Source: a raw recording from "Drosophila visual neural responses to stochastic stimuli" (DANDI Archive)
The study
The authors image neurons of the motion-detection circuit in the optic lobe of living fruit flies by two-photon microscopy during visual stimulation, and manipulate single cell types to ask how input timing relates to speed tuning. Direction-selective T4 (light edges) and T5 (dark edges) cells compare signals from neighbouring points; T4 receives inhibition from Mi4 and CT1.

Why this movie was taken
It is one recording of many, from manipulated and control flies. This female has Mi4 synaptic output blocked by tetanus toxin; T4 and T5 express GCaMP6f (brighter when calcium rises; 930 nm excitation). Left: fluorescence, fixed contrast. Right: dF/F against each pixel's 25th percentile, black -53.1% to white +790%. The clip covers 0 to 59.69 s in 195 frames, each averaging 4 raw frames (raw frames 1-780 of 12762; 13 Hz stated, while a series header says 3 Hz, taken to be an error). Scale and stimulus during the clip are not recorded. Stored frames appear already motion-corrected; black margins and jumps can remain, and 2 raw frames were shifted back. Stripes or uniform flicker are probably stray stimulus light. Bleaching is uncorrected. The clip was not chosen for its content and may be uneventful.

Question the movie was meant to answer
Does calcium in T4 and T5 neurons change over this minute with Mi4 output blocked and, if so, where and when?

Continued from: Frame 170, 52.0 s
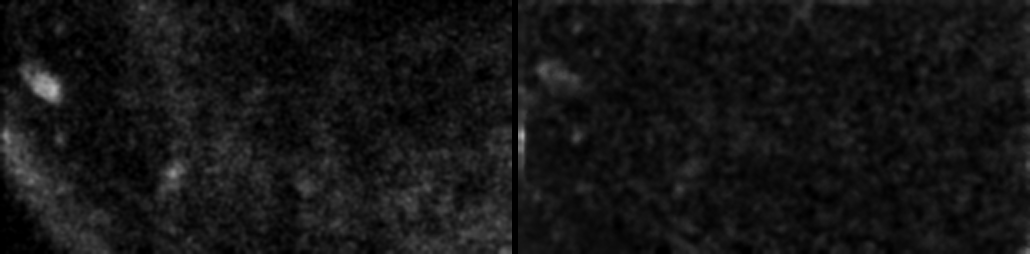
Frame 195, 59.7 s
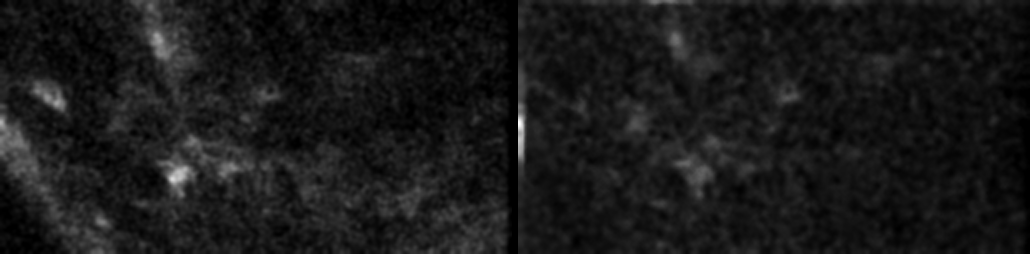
T4 and T5 calcium rises again at several separate sites as the clip ends, after mostly quiet neuropil. Processes around the persistent punctum strengthen from about 58.8 s. By 59.7 s a branched cluster at the punctum, a patch in neuropil beyond the cell body-like structure and the small deeper site described below are all moderately raised in dF/F. An edge may be driving several retinotopic neighbours at once, but with no later frames, direction and decay cannot be judged. Thin dF/F edges beside the cell body-like structure at 57.2, 58.5 and 59.4 s show movement, so refocusing may contribute.

Earlier, two neighbouring puncta, probably terminals, brighten from about 53.2 s, peak at 54.5 to 54.8 s and fade by 56.0 s. They lie at the same site as the small deeper patch that peaked at 48.9 s, and the site is active again by 58.2 s. The persistent punctum stays visible throughout, favouring a small, repeated local calcium response there, although a terminal drifting in and out of focus could look similar.

Over the minute, these cells show episodic, often travelling responses despite the Mi4 block, but whether their timing or strength is altered needs matched controls and the stimulus record.

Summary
T4 and T5 neurons compute the direction of moving light and dark edges by comparing inputs from neighbouring points. Because their arrays are retinotopic, a moving edge should recruit neighbouring cells in turn, and GCaMP6f reports the resulting calcium. Here Mi4 cannot release transmitter, which removes one of T4's inhibitory inputs.

The cells stayed mostly quiet until 10.8 s, apart from one weak patch. Calcium then rose in the deep neuropil from 11.1 s and in the marginal strip at 11.4 s, and travelled away from the strip, reaching the far border at 13.2 s, where activity lingered to about 19 s. A weaker response ran the same way from 23.1 to 25.5 s. From 32.9 to 35.7 s a strong response ran the opposite way, from the far border inward, with the strip active from 34.5 s. A second, weaker reversed response came at 45.2-48.3 s. All four crossed the neuropil at a similar pace. One small site brightened repeatedly at 47.4, 48.9, 54.5 and 58.2 s, and several sites were rising at 59.7 s. Between responses, most deep neuropil returned to baseline. Tissue shifts and refocusing recurred throughout.

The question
Yes, calcium changes, chiefly in four travelling episodes; the movie answers this part clearly. At 30.2 s the neuropil is near baseline. At 12.6 s two puncta far from the strip are strongly active, and at 35.1 s branched processes midway inward and the strip are active in both fluorescence and dF/F. The cell body-like structure moves far less than the fronts, so displacement cannot explain them.

The timing is probably set by the stimulus. Another Mi4-blocked fly peaks at 12.3, 24.9, 35.4 and 48.0 s of its recording, and a control with the Mi1 driver but no toxin at 12.3, 24.6, 34.8 and 47.1 s, against 12.0, 24.3, 35.4 and 47.7 s here; in all three the fronts reverse direction between the first two and last two episodes. Travelling responses at these times therefore do not depend on the Mi4 block. The other flies examined match less clearly: a Tm3-driver control shows only the first episode clearly, and a third Mi4-blocked fly and a CT1-blocked fly are too unsteady to judge.

Exact sites and decay times are only partly answered because focus varies. Whether Mi4 block alters strength, fine timing or direction tuning is not answered: these few flies differ in imaging plane, no control with the Mi4 driver was examined, the stimulus record is missing, and T4 and T5 are not distinguished.

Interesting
1. The second response in each direction is weaker here: its largest active area is about a fifth of the first in one direction and a quarter in the other. Adaptation is one explanation, but in the Mi1-driver control the second response is nearly as strong as the first in each direction. The two may instead be different stimuli, such as edges of opposite contrast. The weakening is secure in this clip, its cause is not. Test: align the responses to the stimulus log and compare many repeats.

2. The marginal strip responds about fourfold in the first and third episodes, weakly or hardly at all in the second and fourth, and its order along its length reverses with the deep response. Similar strips in the second Mi4-blocked fly and the Mi1-driver control also respond most in episodes one and three. T4 dendrites lie in medulla layer 10 and T5 dendrites in lobula layer 1 (PMC6338461), while both send terminals to the lobula plate, so the strip may be one dendritic layer, driven by one edge contrast, and the deep neuropil the lobula plate. The pattern is fairly secure; this identity is a guess. Test: T4- or T5-specific labelling, anatomical layers and separate light and dark edges.

3. Far-border activity outlasts the first advance by several seconds, longer than GCaMP6f decay alone would suggest. Slow or repeated drive, or weakened inhibition, could sustain it. Confidence is low, since its rebound at 16.3-16.9 s coincides with a tissue shift. Test: brief, isolated edges in control and Mi4-blocked flies, with a second, calcium-insensitive fluorophore.

